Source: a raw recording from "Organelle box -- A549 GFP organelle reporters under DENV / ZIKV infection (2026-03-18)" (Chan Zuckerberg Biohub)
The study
Live A549 human lung adenocarcinoma cells, each well carrying one of six GFP-tagged organelle markers, were imaged in 3D every 6 hours on a spinning-disk confocal in two uninfected wells, a dengue-virus well and a Zika-virus well. With this marker there are 9 dengue, 8 Zika and 16 uninfected fields.

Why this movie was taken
It is one field of the dengue well (C5), part of a collection for comparing organelles across conditions; it was not chosen for what it shows and may be uneventful. Left: GFP-tagged ATP1B3, a plasma membrane marker, as a maximum projection that may not span the cells' whole depth; gamma 0.7, fixed contrast, brightest parts can saturate. Right: label-free phase, one plane, reconstructed from brightfield. No channel reports which cells are infected. Four frames, at 0, 6, 12 and 18 h after the first; filming began a few hours after virus was added, dose not given. Scale 0.353 µm per pixel. Cells can move, divide or detach unseen between frames. Bleaching, drift and focus are uncorrected; fields of one well may overlap and are not independent replicates.

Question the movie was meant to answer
Do the distribution or brightness of the ATP1B3 reporter, or the shape and number of cells, change over 18 h in the dengue well, and does any change differ from uninfected wells?

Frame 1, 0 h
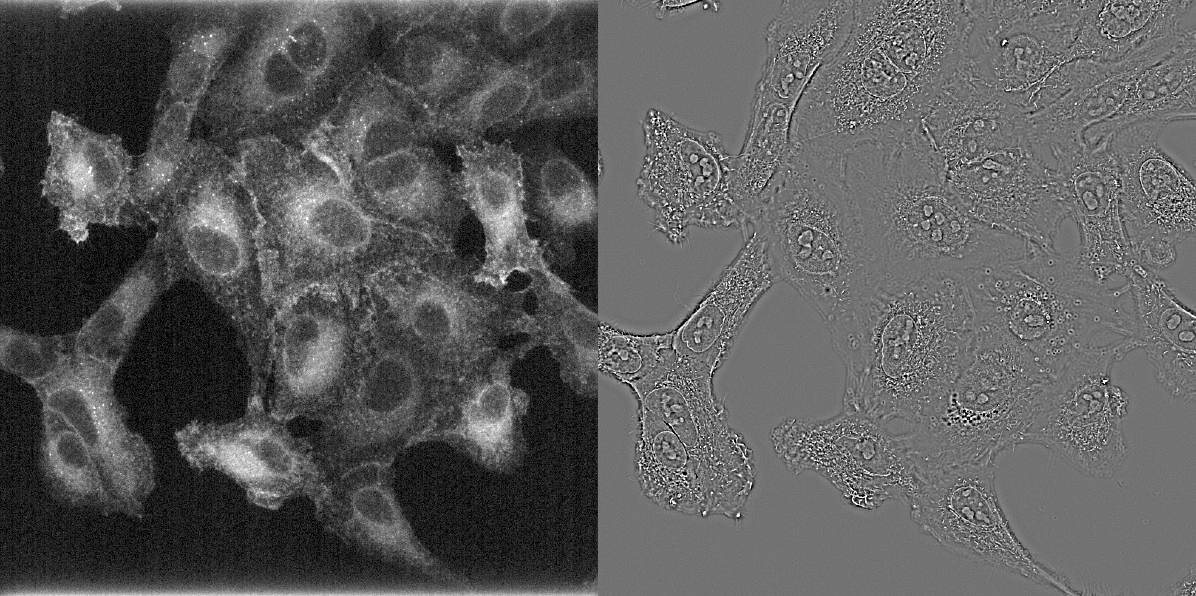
These A549 cells carry GFP on ATP1B3, the β3 subunit of the sodium-potassium pump. From other work, β subunits are made in the ER, pair there with the catalytic α subunit, and escort it through the Golgi to the plasma membrane, where the pump maintains the ion gradients behind cell volume and membrane potential. Dengue virus enters by endocytosis, then translates its polyprotein and replicates its RNA on remodelled ER. Infection could therefore disturb the reporter's synthesis, export or recycling, or cell adhesion and survival.

At this first time point the cells hold the reporter in two main pools. Ruffled free margins and some cell-cell borders are bright, as expected for surface protein, but much signal lies around the nucleus and rims the nuclear envelope, which suggests a substantial ER pool, perhaps enlarged by overexpression. Scattered puncta are probably endosomes or transport carriers. Nuclei stay dark even in projection, so the upper membrane is either dim or not fully sampled.

The cells form a spread, incomplete sheet, with intact nuclei, clear nucleoli and no widespread rounding. One cell is packed with dark perinuclear granules, possibly lipid droplets. Brightness differs between neighbours, probably through expression and thickness; none of this identifies infected cells.

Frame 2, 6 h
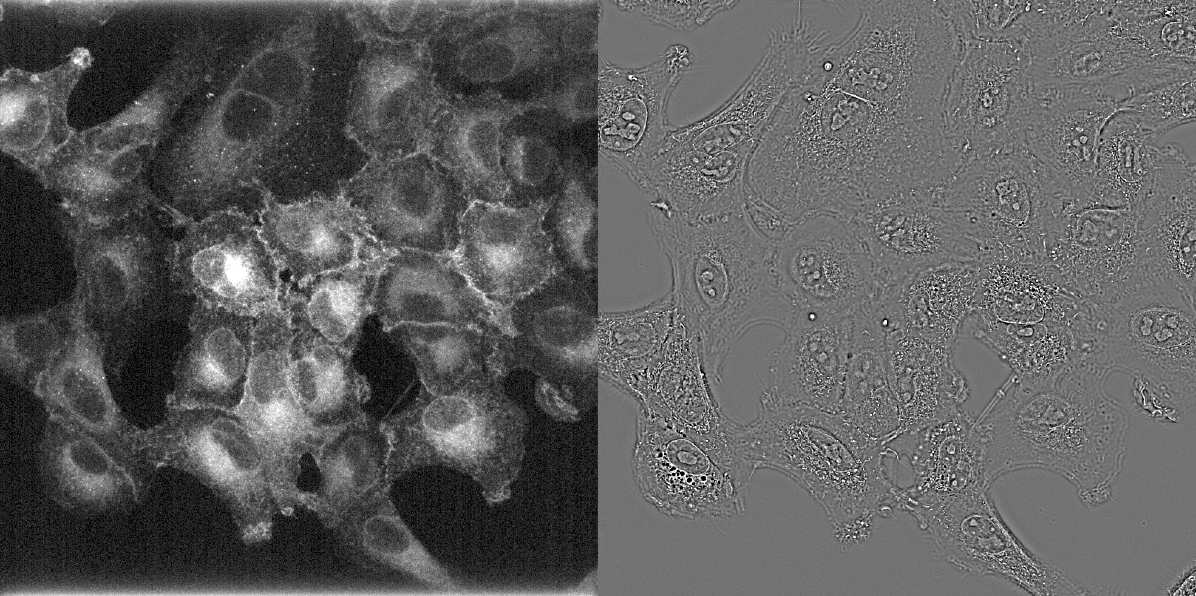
The sheet has been reorganised by migration and probably by unseen divisions: the centre, held at 0 h by a few broad cells, now contains more, smaller and more closely packed ones. Most individuals cannot be matched across six hours, so I cannot separate division from cells moving in.

The cells have also begun to gather ATP1B3 into a dense patch on one side of the nucleus. Compact patches were rare at 0 h and now mark about a dozen cells, one of them bright enough to saturate. The patch could be Golgi or recycling endosomes, or ER drawn together; from other work, dengue and Zika viruses gather ER into large perinuclear replication compartments (PMC10754076). Greater cell height or altered focus could also concentrate the signal, without more synthesis or blocked export. Shared borders are sharper too, where two pump-bearing membranes lie side by side. A large binucleate cell that is probably the same one as at 0 h has instead dimmed, so the brightening is not uniform.

Most cells remain attached with intact nuclei. One at the sheet's edge has conspicuous perinuclear vacuoles or droplets, and a small shrivelled body may be a dying cell or fragment. Neither is specific to dengue.

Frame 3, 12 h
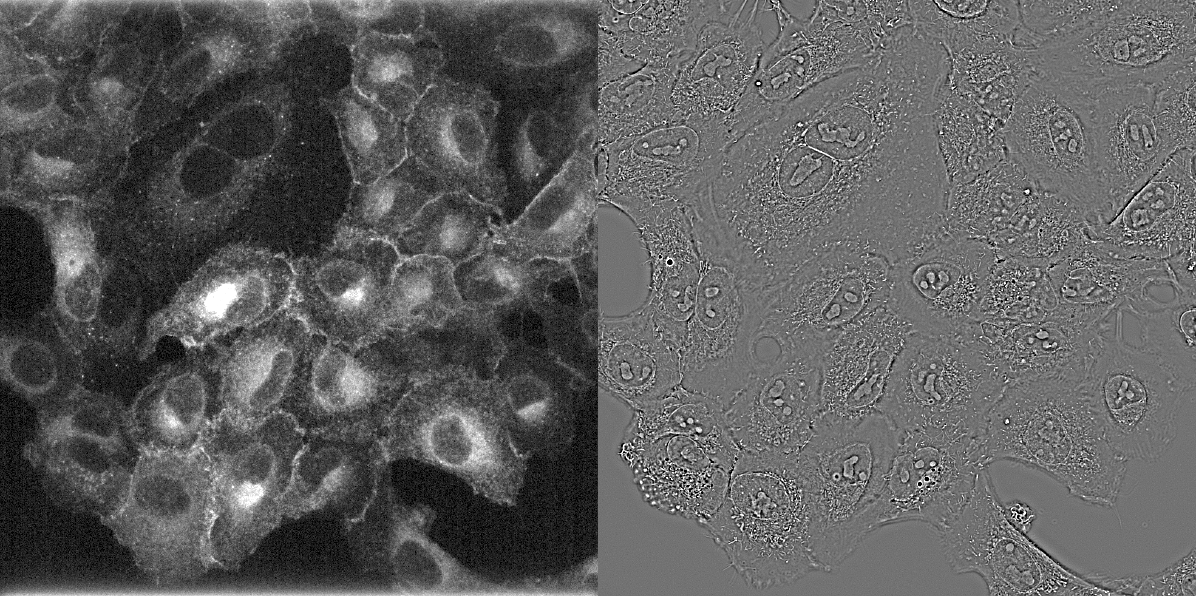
Cells across the field now hold ATP1B3 in compact patches beside the nucleus, more of them than at 6 h (about 20 against about a dozen), with three saturated at least in part. The patches sit against or indent the nucleus, while the rest of the cytoplasm and the nuclear rim are fainter in many cells, so the diffuse pool appears to be drawing together. In three uninfected fields at this hour most cells keep a diffuse pool with a clear nuclear rim and few such patches, even where cells cover a similar area to two other dengue fields that do show patches, so packing alone is a weak explanation. Dengue gathering ER into a perinuclear replication compartment (PMC10754076) would fit, as would an enlarged or loaded Golgi or recycling compartment. No marker here tells these apart or shows which cells are infected.

The reporter still lines many cell-cell borders, so surface pump has not been broadly lost, though stable older protein could mask slower export. One spread cell at the lower edge has diffuse signal and no patch, and the binucleate cell remains dim, so the response is not uniform.

The A549 sheet is still closing up: cells have spread or moved into several of the central gaps and the lower edge has advanced, so adhesion and motility are largely intact. Vacuoles or granules are still seen in cells at the lower edge, and a small granular body suggests isolated debris or death, without widespread rounding.

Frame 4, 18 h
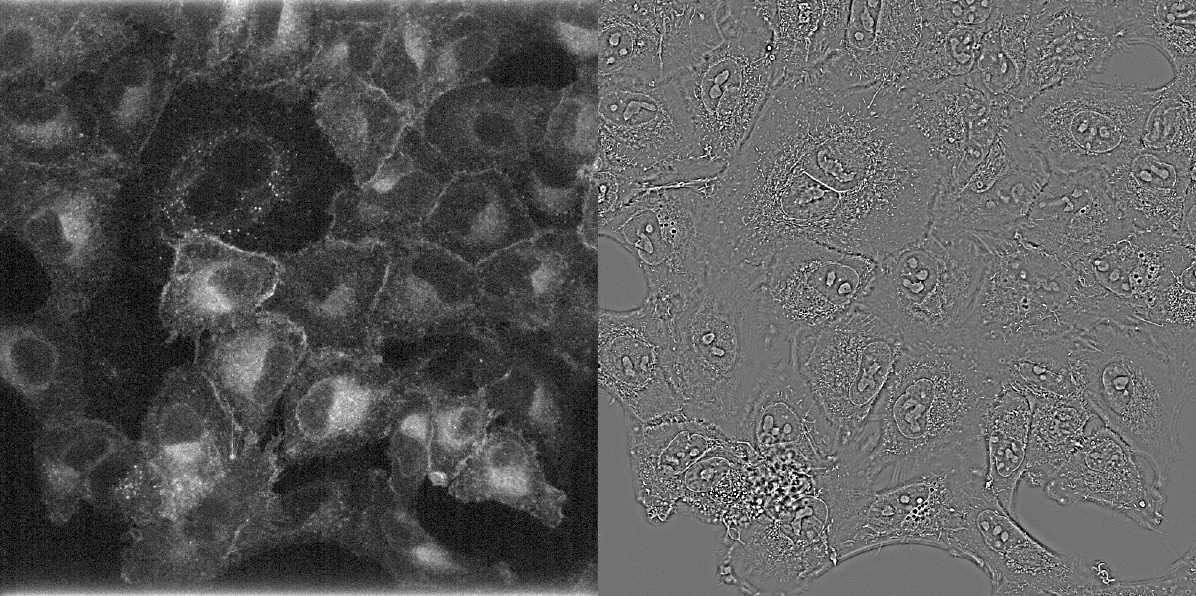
Many cells still hold ATP1B3 in compact patches beside the nucleus, but the reporter has dimmed across the sheet. The typical signal over cells is about a quarter lower than at 12 h. In what is probably the same cell, matched by its two nucleoli, the patch that was saturated at 12 h is now dimmer, while one stretch of border is sharper. Delivery to the surface could contribute, but loss of reporter, flattening, focus or bleaching could too, so this does not show that export has recovered. Three uninfected fields dimmed less over the whole 18 h (14 to 19%, against 29 to 37% in three dengue fields), so bleaching alone may not account for the loss. From other work, dengue-2 halved ATP1B3 in the nuclear fraction of A549 cells at 28 h after infection (PMC3966871).

The binucleate cell has lost more of its diffuse signal, and bright puncta around its nuclei are about twice as numerous as at 12 h; phase granules also gather there. These are probably endosomes or lysosomes holding internalised reporter, or autofluorescent lysosomal material.

At the lower edge, a coarse granular mass with mottled signal adjoins the reporter patch of a cell whose nucleus is intact. It could be that cell's own vacuolated cytoplasm, or a dying cell or its debris lying on top. Nearby, several compact cells occupy the place of one broad cell, through unseen division or migration. Most cells remain spread with intact nuclei, so there is no widespread cytopathic effect.

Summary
ATP1B3 is a sodium-potassium pump β subunit which, from other work, is assembled with the α subunit in the ER and carried through the Golgi to the plasma membrane (PMC8192048). Signal at cell borders therefore reports mainly surface protein, and signal beside the nucleus reports protein in synthesis, transit or recycling. At 0 h, broad A549 cells carried the reporter on ruffled free margins and in a diffuse perinuclear pool that rimmed the nuclei. By 6 h, more numerous, smaller cells filled the centre, through migration and probably division, and about a dozen cells had a compact juxtanuclear patch, one already saturated. At 12 h the sheet had closed several gaps and about 20 cells had patches. By 18 h many patches remained but the reporter was dimmer across the sheet, while borders stayed outlined. A binucleate cell dimmed throughout and had more bright perinuclear puncta at 18 h. Most cells stayed attached with intact nuclei, despite local vacuolation and a granular mass at 18 h.

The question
Reporter distribution changes: a diffuse perinuclear pool gives way in many cells to compact juxtanuclear patches. This probably differs from uninfected wells. By the same count, patches rose from 2 at 0 h to between 18 and 21 per field at 12 h in three dengue fields, this one included, but stayed between 3 and 6 at 12 h in three uninfected fields. At similar cover (about 71 to 77% of the field) the other two dengue fields still had more patches, so crowding alone is a weak explanation. Brightness also falls more: the typical signal over cells dropped by 29 to 37% over 18 h in the dengue fields and 14 to 19% in the uninfected ones, so shared bleaching may explain part but probably not all of it. Cell number and cover rise in both conditions as gaps close, and cells entering the field prevent a measure of proliferation. No widespread rounding or loss occurs here, and droplet-filled or granular cells also appear in uninfected fields. All three dengue fields come from one well, the uninfected fields from two, and infection is unmarked, so a well effect cannot be excluded and dengue is not shown to be the cause.

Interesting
1. The juxtanuclear patches that form from 6 h are the strongest candidate for an infection effect. From other work, dengue and Zika gather ER into perinuclear replication compartments (PMC10754076), and perinuclear ER signal grows over 20 h of dengue infection (PMC9640912); ER-held reporter could be swept in. An enlarged or loaded Golgi is the main alternative. The patches and their excess over uninfected fields are clear; their identity is not. ER and Golgi markers with double-stranded RNA or viral antigen staining would decide, and would show whether patch-bearing cells are the infected ones.

2. The reporter dims more in the dengue fields. Reduced synthesis or faster turnover would fit a proteomic study in which dengue-2 halved ATP1B3 in the nuclear fraction of A549 cells at 28 h (PMC3966871), but that is one fraction, and thinning as cells spread could also lower the signal here. Volume-integrated signal, surface labelling and a bleaching control in each well would test it.

3. The binucleate cell dims, then has about twice as many perinuclear puncta at 18 h as at 12 h. A binucleate cell in another dengue field had such puncta from the start, so they may belong to large, thin cells rather than to a late event. LAMP1 staining and an unlabelled control for autofluorescence would separate lysosomal reporter from background.

4. A granular mass with mottled signal adjoins a cell with an intact nucleus at 18 h. It could be vacuolated cytoplasm, a dying cell or debris; I am confident it is abnormal, but not that dengue caused it. Faster imaging with a death dye, followed by viral antigen staining, would test this.

